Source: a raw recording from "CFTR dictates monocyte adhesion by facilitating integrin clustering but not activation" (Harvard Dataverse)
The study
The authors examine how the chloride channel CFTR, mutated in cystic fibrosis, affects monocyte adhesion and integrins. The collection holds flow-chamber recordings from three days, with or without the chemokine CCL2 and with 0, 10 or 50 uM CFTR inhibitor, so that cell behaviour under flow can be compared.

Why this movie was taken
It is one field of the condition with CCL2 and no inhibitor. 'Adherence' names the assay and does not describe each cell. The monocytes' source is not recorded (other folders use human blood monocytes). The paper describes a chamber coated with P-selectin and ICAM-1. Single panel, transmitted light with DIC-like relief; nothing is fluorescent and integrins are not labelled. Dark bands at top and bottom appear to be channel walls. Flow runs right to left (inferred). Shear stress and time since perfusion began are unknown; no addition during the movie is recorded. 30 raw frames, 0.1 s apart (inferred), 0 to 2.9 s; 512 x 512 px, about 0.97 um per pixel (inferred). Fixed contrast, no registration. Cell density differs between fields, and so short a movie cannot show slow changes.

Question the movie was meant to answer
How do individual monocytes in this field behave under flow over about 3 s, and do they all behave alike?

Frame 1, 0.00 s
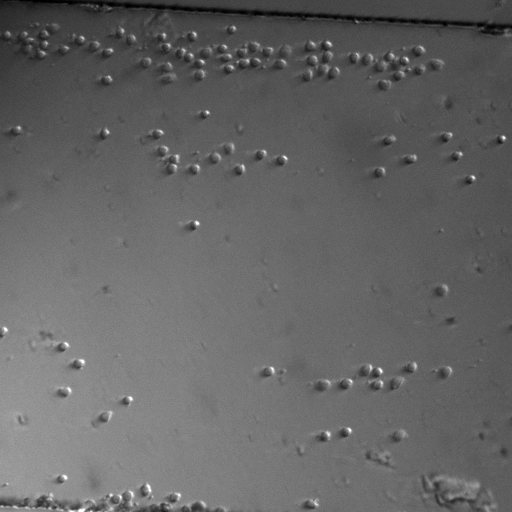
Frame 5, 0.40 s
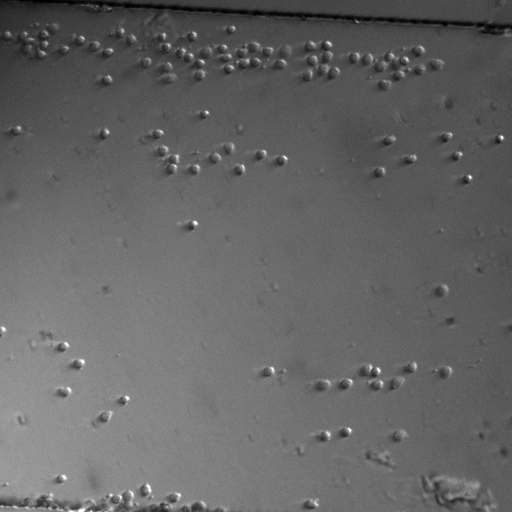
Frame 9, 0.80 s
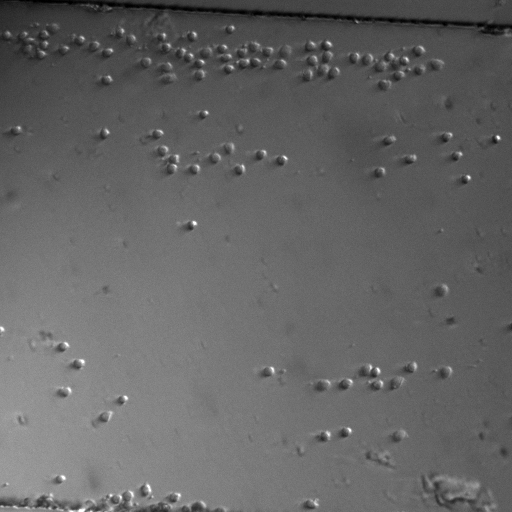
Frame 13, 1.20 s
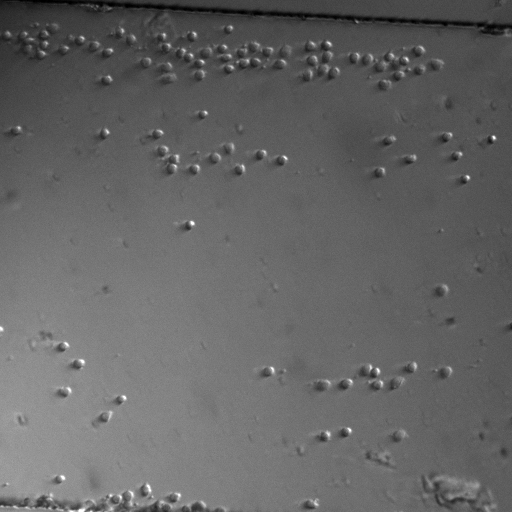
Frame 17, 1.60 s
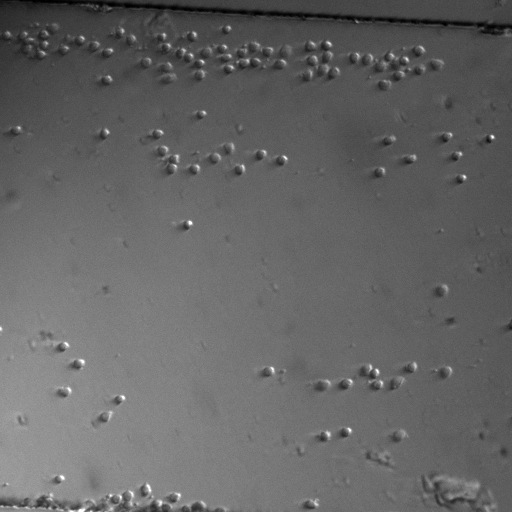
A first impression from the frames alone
Holding is nearly all-or-none, and the cells still rolling are not slowed. Seen: most cells stay within about 0.1 µm while about a tenth move at averages of about 1-7 µm/s, with few in between. The summary's companion tracking gives a median roller speed of about 3 µm/s here and 2 µm/s without CCL2. If CCL2 strengthened adhesion in a graded way in every cell, the residual rollers should be slower. Their normal speed suggests (inference) a per-cell switch, with some cells unresponsive, perhaps low in CCR2, or out of contact with the chemokine.

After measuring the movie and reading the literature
CCL2 stops most monocytes; the rest roll on
In four fields with the chemokine CCL2, 602 of 747 tracked objects stood still and 117 still rolled at speeds no lower than in two untreated fields; those still rolling tended to look smaller, but what keeps them rolling was not tested.

What could not be tested comes first: cell type, CCR2, integrin state, and arrest over minutes. A joint model of size and crowding failed to run, and the source paper could not be opened.

Monocytes roll on P-selectin and stop when a chemokine activates integrins that bind ICAM-1. The observed split is real. In the main movie 104 of 113 tracked objects stayed below 0.1 um/s and 7 rolled above 1. Over four CCL2 fields 602 of 747 were held, 24 moved at 0.1-0.5 and 117 faster; in two untreated fields 536 of 558 moved above 0.5. Residual rollers had field medians of 2.2-3.2 um/s against 1.6 and 2.2. They are not slowed on average, though they paused more often, which may be a partial response or tracker jumps. Whether they are faster is unproven.

Could the processing have made this? Drift and static patches read near zero, and synthetic motion was recovered. There is no projection. Averaged, aligned frames were used only for size. The excerpt is 3 s; cells leaving the field, cells faster than about 39 um/s and some flat, low-relief cells in field 8 were missed, so the rolling share is approximate.

The inferred per-cell switch is only partly supported. Graded bond strengthening under constant shear can also stop cells abruptly, and slowed cells that stopped are no longer counted as rollers. Rollers also look smaller: 58 of 186 cells below 7 um relief length rolled, against 1 of 117 above 8.6; untreated cells rolled at all sizes. A less responsive small class, monocyte or contaminating lymphocyte, is thus my best guess, at about 0.35.

Much speaks against certainty. Of the 186 smallest cells 128 were held. Field 8 gives 35 of the 58 small rollers, yet outline area there shows no roller/held difference (p 0.12) and its rollers exceed untreated ones in area. Small-looking objects are commoner in CCL2 fields overall (28% v 14% of untreated rollers), so optics or preparation may shift size. Rollers lie farther from held cells than chance, which allows uneven coating. Recent arrival is open: one possible stop and one release were seen in 3 s.

Partial chemokine arrest of rolling monocytes is known (PMC1839892), as is CCL2-driven adhesion (PMC3656870). What remains is that, in four fields of one day, rollers that escape CCL2 are not slowed and tend to look smaller. Staining tracked rollers for CD14, CD3 and CCR2, and following them for minutes, would decide why.

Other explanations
1. Time: rollers are recent arrivals that would stop later. For: many held cells look spread and so may be older; newly arrived cells may look rounder and shorter; CCL2 rollers pause more often. Against: about one possible stop (field 8) and one release confirmed by eye in ~3 s; the other flagged changes in CCL2 fields look like tracker jumps. Three seconds cannot exclude arrest after a minute. ~0.25.
2. Place: patchy coating or sheltering. For: rollers lie farther from held cells (median nearest held cell 37, 33, 33, 21 px v shuffled 14-16; p 0.0005-0.005), in 4 of 4 fields. Against: 36-83% share a streamline (+/-6 px) with a held cell. ~0.2.
3. Per-cell switch in otherwise equal monocytes, as first written. For: the speed valley and unslowed rollers. Against: a graded rise in bonds under constant shear can also stop cells abruptly (established idea), and survivors alone are measured. ~0.1.
4. Tracking artefact or drift as the cause of the split: excluded by controls. Optics as the cause of the size difference: not excluded, ~0.1.

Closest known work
Nearest opened: PMC1839892 (Tang, Ley and Hunt 2007). It says, citing Smith et al., that with chemokine only a fraction of leukocytes adhere firmly, and describes human monocytes on P-selectin/VCAM-1 with GRO-alpha arresting within seconds. Same: partial arrest of rolling monocytes. Differs: VCAM-1/GRO-alpha; the passages read give no residual-roller speed or size. Left as new: residual rollers with CCL2 on P-selectin/ICAM-1 not slowed and looking smaller.
PMC3656870 (opened; Chu et al. 2013): CCL2 raises THP-1 adhesion to VCAM-1; its model has slowing before arrest. Differs: AFM, no rolling on P-selectin.
PMC13685610 (passages opened): CCL2, monocyte integrin activation and clustering; passages read give no roller speeds.
PMC3392659, PMC3983478 (passages opened): selectin signalling and arrest chemokines in general.
PMC2741492 (abstract only): CD16- monocytes express CCR2 and migrate to CCL2; CD16+ ones express CX3CR1. Not a flow result.
No paper found on smaller CCL2-resistant rollers; a limited search.

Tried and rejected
Slow creeping (0.1-0.5 um/s) in plain tracking: mostly tracker bias; in the main movie 19 objects read median 0.12 tracked, 0.007 direct.
State changes within 3 s: 13 flagged (8 with CCL2, 5 without); most look like jumps between touching cells. Field 8 has one confirmed release and one possible smooth stop; an untreated cell also shows a possible speed-up.
Crowding as the reason for faster CCL2 rollers: no speed-neighbour correlation in any field; matched comparison inconsistent (p 0.01, 0.22, 0.0009, 0.22).
Size as the reason for speed: untreated small cells are slightly slower (1.65 v 1.99 um/s).
Size metrics: relief length agrees in 4 of 4 fields; outline area on isolated cells gives p 0.05, 0.008, 8e-5 and 0.12. Energy radius, rollers v held: 4.19 v 4.65, 4.35 v 4.75, 4.33 v 4.64, field 8 4.32 v 4.47; untreated rollers 4.59 and 4.44.
My first version said spreading of held cells cannot explain the size difference; withdrawn, because apparent size also shifts between conditions.
Joint regression and size-matched speeds failed to run.

